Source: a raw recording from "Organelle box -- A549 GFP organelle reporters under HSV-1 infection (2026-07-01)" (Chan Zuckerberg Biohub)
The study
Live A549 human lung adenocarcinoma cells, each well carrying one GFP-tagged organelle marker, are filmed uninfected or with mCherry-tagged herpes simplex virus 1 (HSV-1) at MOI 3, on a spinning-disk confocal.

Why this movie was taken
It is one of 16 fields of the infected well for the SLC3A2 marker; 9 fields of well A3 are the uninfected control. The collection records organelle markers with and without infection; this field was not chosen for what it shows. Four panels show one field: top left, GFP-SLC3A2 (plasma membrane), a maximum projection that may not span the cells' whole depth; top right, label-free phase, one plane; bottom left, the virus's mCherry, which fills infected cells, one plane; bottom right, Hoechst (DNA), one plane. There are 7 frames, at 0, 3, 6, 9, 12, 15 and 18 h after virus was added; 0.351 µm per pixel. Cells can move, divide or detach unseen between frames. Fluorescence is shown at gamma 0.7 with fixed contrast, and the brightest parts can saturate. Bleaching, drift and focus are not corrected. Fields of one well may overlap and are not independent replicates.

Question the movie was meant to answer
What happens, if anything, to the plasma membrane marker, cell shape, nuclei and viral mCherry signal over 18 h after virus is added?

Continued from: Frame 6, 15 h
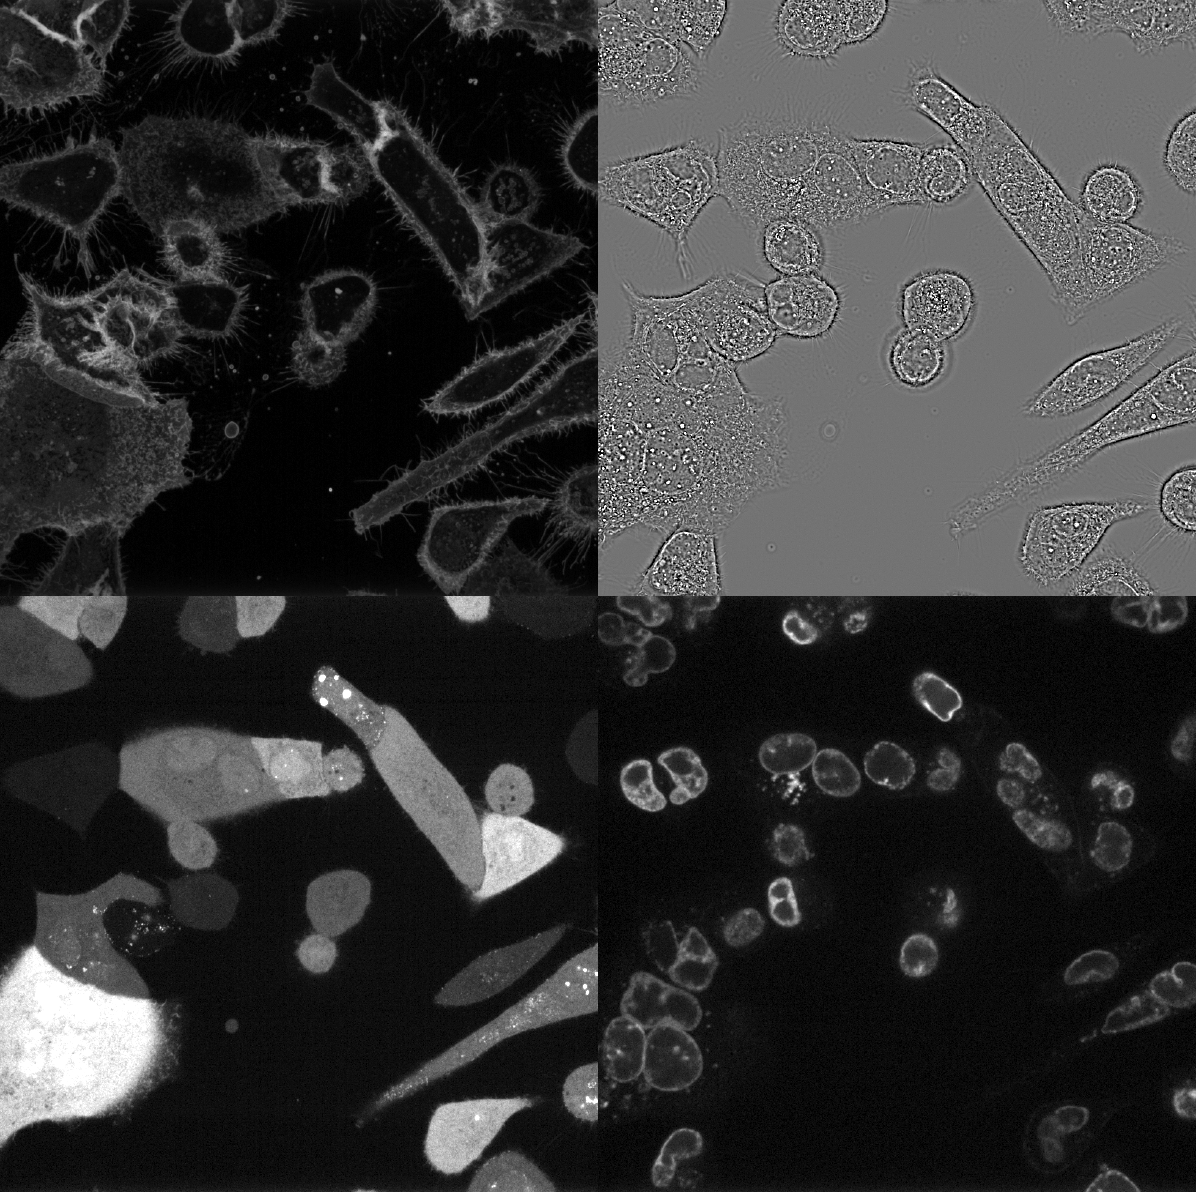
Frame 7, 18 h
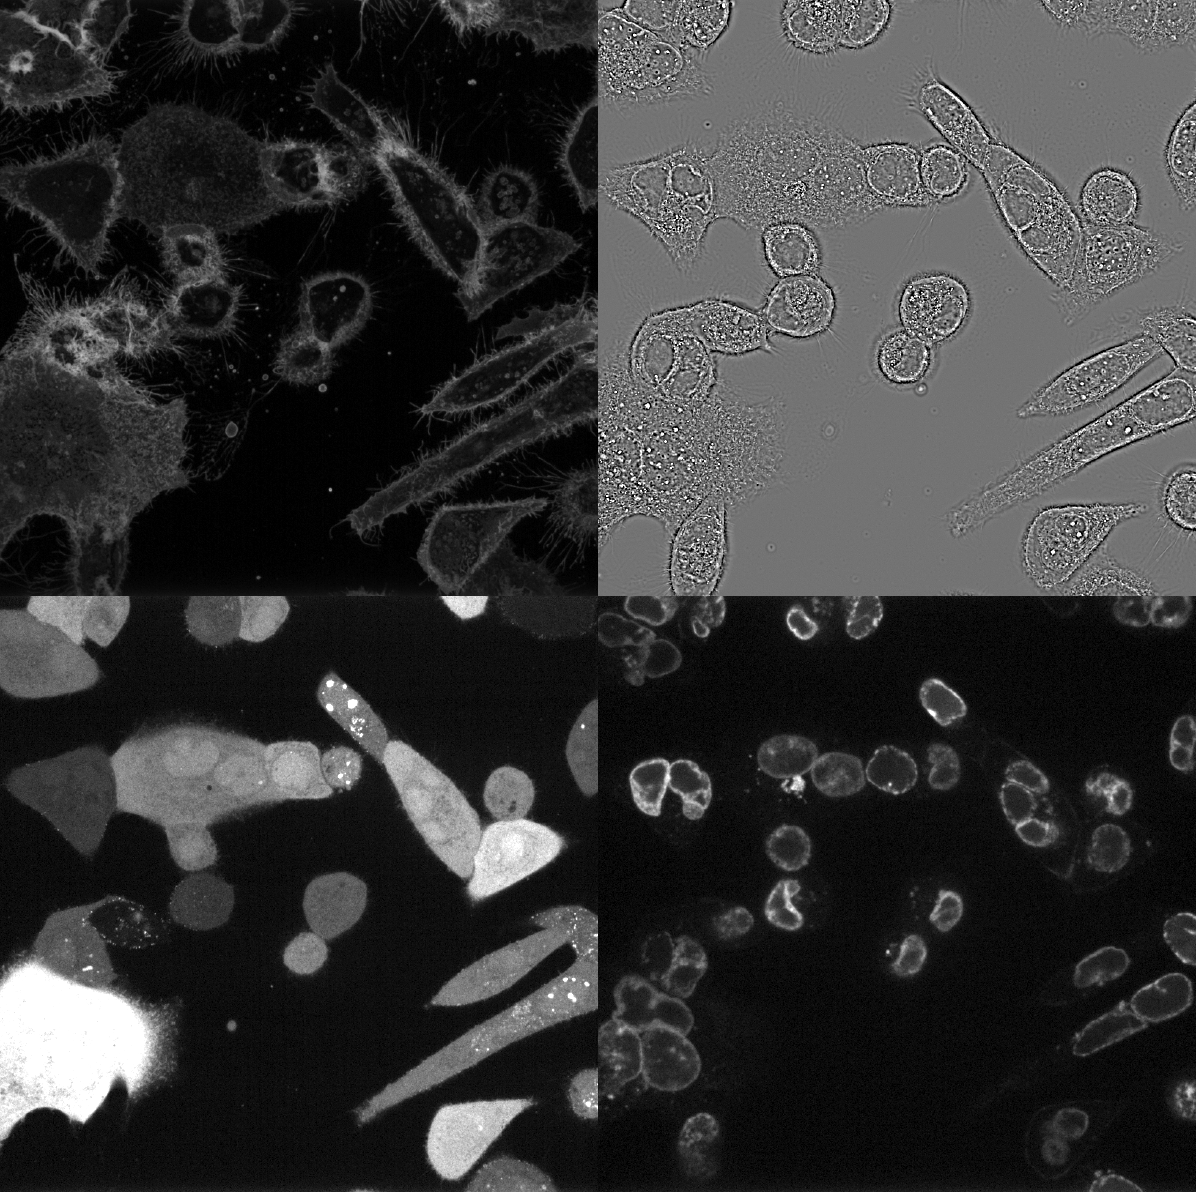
Infection is now late but not yet lytic here: the cells keep making viral protein on a reduced spread area, yet stay intact. The left binucleate cell and the narrow spindle cell at right brighten clearly in mCherry. The elongated cell shortens and widens as its three nuclei become Hoechst-rimmed with emptied interiors and brighter in mCherry than its cytoplasm, so viral protein is probably concentrating where replication compartments displace chromatin. The small round cell beside the central expressers gains mCherry granules, probably assembly sites or aggregates. The punctate cell beside the lower-left group still has only a faint diffuse signal under its puncta, so weak expression and uptake from neighbours both remain possible.

The cell bordering the giant cell has collapsed into a rounded body with dense SLC3A2 folds and retraction fibres, while the giant cell largely stays spread. SLC3A2 still marks the surface. Ring-like patches, about 2–3 µm across, overlie the round cell at right and several other cells, but a projection cannot place them on the nuclear envelope. Cells cover only about 36% of the field, against 87–93% in three uninfected fields that started at 58–80%, so the lost spreading is associated with infection, although each condition is a single well.

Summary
HSV-1 turns these A549 nuclei over to viral gene expression and probably DNA replication, while the cells lose spread area and neighbour contacts. At 0 h they form a gapped sheet outlined by SLC3A2, the surface partner of amino acid transporters and β1 integrins, with no detectable mCherry. Some cells draw back by 3 h. By 6 h many are rounded or spindle-shaped on retraction fibres, and several show faint viral mCherry. Expression is strong but uneven at 9 h, includes most cells by 12 h and nearly every cell by 15 h. Late onset could reflect low dose, slow entry, host-cell state or spread from neighbours. From 6 h, more nuclei develop Hoechst-poor cavities with DNA at the rim, as expected if replication compartments displace host chromatin (PMC6832731). By 15–18 h several nuclei hold more mCherry than their cytoplasm, suggesting viral protein accumulates there. SLC3A2 stays mainly at the surface but dims, and ring-like SLC3A2 patches appear over many expressing cells from 9–12 h. Most cells remain intact without obvious widespread lysis at 18 h.

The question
This movie and its uninfected fields answer most of it. Viral mCherry rises from background at 0–3 h to faint at 6 h, in about half the nuclei's cells at 9 h and nearly all at 15–18 h; uninfected fields stay at background. Nuclei progress from textured ovals to emptied, rimmed or folded forms, while uninfected nuclei keep their texture. Cell cover falls from 77% to 51% at 6 h and about 35% from 12 h; two other infected fields end at 36–39%, whereas three uninfected fields fill to 87–93%. Retraction therefore goes with infection, though some cells respread and each condition is one well. SLC3A2 signal per covered area falls about 40% in three infected fields but stays level or rises slightly in uninfected ones, so bleaching alone does not explain it. Reduced synthesis, turnover, or membrane lying above the projection in rounded cells could. No clear nuclear-envelope ring of SLC3A2 forms, although CD98 heavy chain reaches the nuclear membrane in other HSV-1 work (PMC8146395).

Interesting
1. Adhesion and visible viral expression are uncoupled: the gap-side pair rounded by 9 h while nearly dark, yet the brightest giant cell stays spread at 18 h. Uninfected cells do not retract, which makes a general culture effect unlikely. Early viral proteins, incoming particles or signals from neighbours could act. The mismatch is clear, its cause is not. Compare UV-inactivated virus, staining for immediate-early ICP4.
2. Some infected cells probably fuse. Two lower-left cells, separated at 3 h, share continuous cytoplasm by 6 h and three clustered nuclei by 9 h; the elongated cell gains a third nucleus by 15 h as a small neighbour, first matching its mCherry at 12 h, disappears (moderate confidence; overlap could mimic it). SLC3A2 may matter, since antibodies to CD98 heavy chain alter virus-driven cell fusion (PMC8146395). Mix cells with two nuclear labels and image every 10 minutes, with and without glycoprotein B.
3. One cell beside the giant cell's neighbour carries mCherry puncta over only a faint diffuse signal at 12–18 h. It may express weakly, restrict infection or have taken up viral material (moderate confidence in the pattern, low in the cause). Stain for ICP4 and lysosomal LAMP1, and block endocytosis.
4. Ring-like SLC3A2 patches, about 2–3 µm across, build up over many infected cells from 9–12 h and were not evident in uninfected fields, whose bright flat surfaces could hide them. Internal vesicles, surface domains and nuclear-membrane deposits are all possible. Image z-stacks with lamin and endosome markers.

